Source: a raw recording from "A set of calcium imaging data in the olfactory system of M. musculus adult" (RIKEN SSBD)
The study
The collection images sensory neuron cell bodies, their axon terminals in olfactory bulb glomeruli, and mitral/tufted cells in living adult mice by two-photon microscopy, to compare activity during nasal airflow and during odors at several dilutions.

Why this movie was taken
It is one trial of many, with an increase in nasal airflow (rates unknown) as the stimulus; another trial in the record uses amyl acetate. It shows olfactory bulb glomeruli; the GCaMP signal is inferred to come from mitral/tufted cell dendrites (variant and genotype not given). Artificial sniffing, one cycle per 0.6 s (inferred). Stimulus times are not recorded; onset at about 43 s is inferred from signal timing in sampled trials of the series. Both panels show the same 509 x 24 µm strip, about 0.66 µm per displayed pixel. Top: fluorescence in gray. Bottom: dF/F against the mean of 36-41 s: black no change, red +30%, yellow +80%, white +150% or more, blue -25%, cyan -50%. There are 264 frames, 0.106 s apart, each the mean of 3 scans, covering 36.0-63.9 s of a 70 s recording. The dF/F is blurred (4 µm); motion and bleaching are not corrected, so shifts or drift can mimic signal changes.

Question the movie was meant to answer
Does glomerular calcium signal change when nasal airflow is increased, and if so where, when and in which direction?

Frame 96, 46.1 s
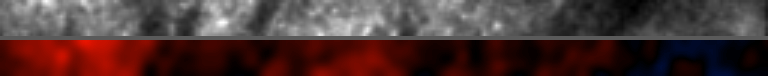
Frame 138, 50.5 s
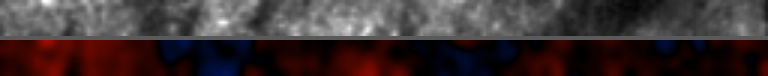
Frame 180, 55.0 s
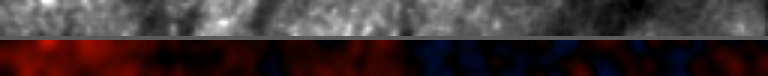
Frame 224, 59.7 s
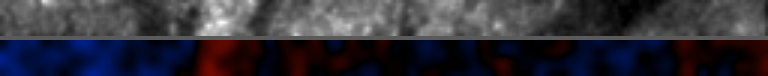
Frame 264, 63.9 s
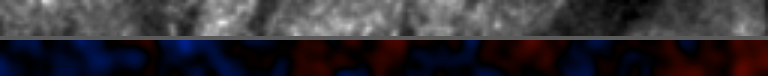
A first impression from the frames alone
Long post-response undershoot that relaxes and deepens again. Signal drops below baseline between 55.5 and 55.9 s and stays about 2-13% low to the end. The kymograph shows no simple recovery: the deficit deepens to about 58 s, lightens around 60-62 s, deepens again near 63 s and lightens at the end. Exponential recovery from adaptation would not wax and wane. Possible causes are lasting inhibition, ongoing network fluctuation or focal movement. The amyl acetate trial reportedly leaves this territory near baseline, so the undershoot may depend on prior excitation.

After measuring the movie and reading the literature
Glomerulus dims after airflow boost ends
In one trial, when an increase in nasal airflow ended, the large left patch of the mouse smell centre fell about 15% below its earlier resting brightness and stayed low for the remaining 8 seconds, but its slow waxing and waning was no larger than its own earlier resting wobble.

The tests that would fix the cause could not be run: there is no repeat of this trial, no calcium-independent channel, no airflow record and no sensory-axon recording of it. What follows is one glomerulus in one airflow trial.

Nasal airflow is raised from about 43 to 55 s. The left glomerulus responds, adapts, and falls below its earlier level when the flow change ends. The fall is in the pixels: first negative frame 185, no frame back at baseline after 55.9 s, cycle-averaged mean -14.4% against a resting scatter of 3.4%. It survives every baseline window and black level tried, at -12 to -19%.

The stated averaging (three scans per frame, 4 µm blur in the colour panel) cannot make an offset-locked drop lasting 8 s. The 28 s excerpt and the 36-41 s reference can: if the reference was itself raised, the drop is a return to rest. Across trials, this glomerulus's post-offset brightness fits the scaling of steady territory r1, while its pre-stimulus brightness does not. This rival is open.

Simple optics fit poorly. The drop spans 6 of 6 sub-columns with no measurable lateral shift and stops at region borders, with mid at +9% and r1 at -1%. But the small patch beside it dims more than spill predicts, and depth movement or absorption was not testable.

The second half of the claim is weak. The signal lightens at 60-62 s and darkens near 63 s, but the same glomerulus swung as much before the stimulus, and all nine other regions rise at the same time. This does not argue against adaptation. No net recovery is visible either.

Does the undershoot depend on prior excitation? In amyl acetate this glomerulus was not excited and stays at baseline, which agrees. Over both movies 4 of 9 excited region-trials undershoot, one marginally, against 0 of 3 unexcited; but the right territory, excited +162% by amyl acetate, ends at only -2.3%. Excitation alone is not sufficient.

My best reading, held at about 40%, is a post-excitatory undershoot by adaptation or slow self-inhibition; this is inference. The nearest opened paper, PMC4801895, reports firing below baseline after stimulation of the parent glomerulus. What remains new is only the stimulus, the glomerular signal and the seconds-long duration, in one trial, and the likely source paper could not be read. Repeats with longer records and a second channel would decide it.

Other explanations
(a) Raised pre-stimulus baseline, about 30%. AA brightness of this glomerulus is 0.605 of its main 36-41 s level, but 0.704-0.712 of its main post-offset level, the latter like r1 (0.693-0.698). The deficit may be a return to rest. For: that match; +5% already at 41-43 s. Against: one trial pair; mid also scales differently (0.795); trial order, bleaching and black level unknown.
(b) Lower or altered airflow after offset, about 10%. For: smaller sniff modulation here. Against: sniff-locked mid stays +5 to +12% with modulation 6.7 vs 4.9 before; would need opposite flow tuning.
(c) Depth movement, absorption by blood, or other optics, about 15%. For: the small patch falls more than spill from the glomerulus predicts; adjoining tissue dims; no second channel; depth motion untested. Against: abrupt at offset; r1 -0.7%; mid +9%; edges of the drop match region borders; texture kept.
(d) Bleaching, about 5%. Against: step-like onset and other regions flat or positive. The small patch does drift down in both trials.
(e) Waxing and waning as a separate inhibitory process: under 10%, could co-occur with any of these.

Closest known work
Nearest: PMC4801895 (opened). After optical stimulation of a cell's parent glomerulus, mitral/tufted firing drops below baseline in 32 of 45 cells ('delayed self-inhibition'), more with more evoked firing. Same: below-baseline phase after excitation of the glomerulus. Differs: brief light pulses, spikes, quantified 8-100 ms after stimulus. Left as new: only the airflow stimulus, the glomerular signal and the duration of seconds, in one trial.
PMC4585128 (opened): mitral/tufted GCaMP2 responses reduced for minutes after 30 s odor, attributed to peripheral adaptation; a reduced evoked response, not a resting undershoot.
PMC8059884 (opened): below-baseline mitral/tufted calcium often with reduced glutamate input, during odor.
PMC3027679 (opened): in rats, low deodorized airflow lowers mitral spontaneous firing; no offset after-effect in passages read.
PMC4254087 (opened): rat mitral cells show spontaneous bursts and pauses over 100 s; relevant to baseline shifts.
PMC12506969 (opened): airflow and bulb inhibition; no undershoot in passages read.
PMC5719977, PMC3610170, PMC11908152, PMC8275716, PMC10904487 (opened, keyword search only): no post-offset undershoot in the passages returned.
PMC6596515 (airflow patterns in the bulb): not in the open collection.

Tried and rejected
Rejected as the main cause: bleaching, lateral motion, saturation, loss of sniff troughs, black level and choice of baseline window. Light spill accounts for the dimming of the adjoining gap but not of the small patch. Waxing and waning as a distinct process: exceptional against AA, not against the region's own baseline, and partly shared by the strip. Undershoot as a general result of excitation: 4 of 9, not supported. Reduced sniff modulation as specific: main x 570-640 falls only slightly relative to local brightness (7.5-8.6 to 6.9%), so a fall of this size is not seen in every undershooting region. The first motion test failed on a library argument, redone.

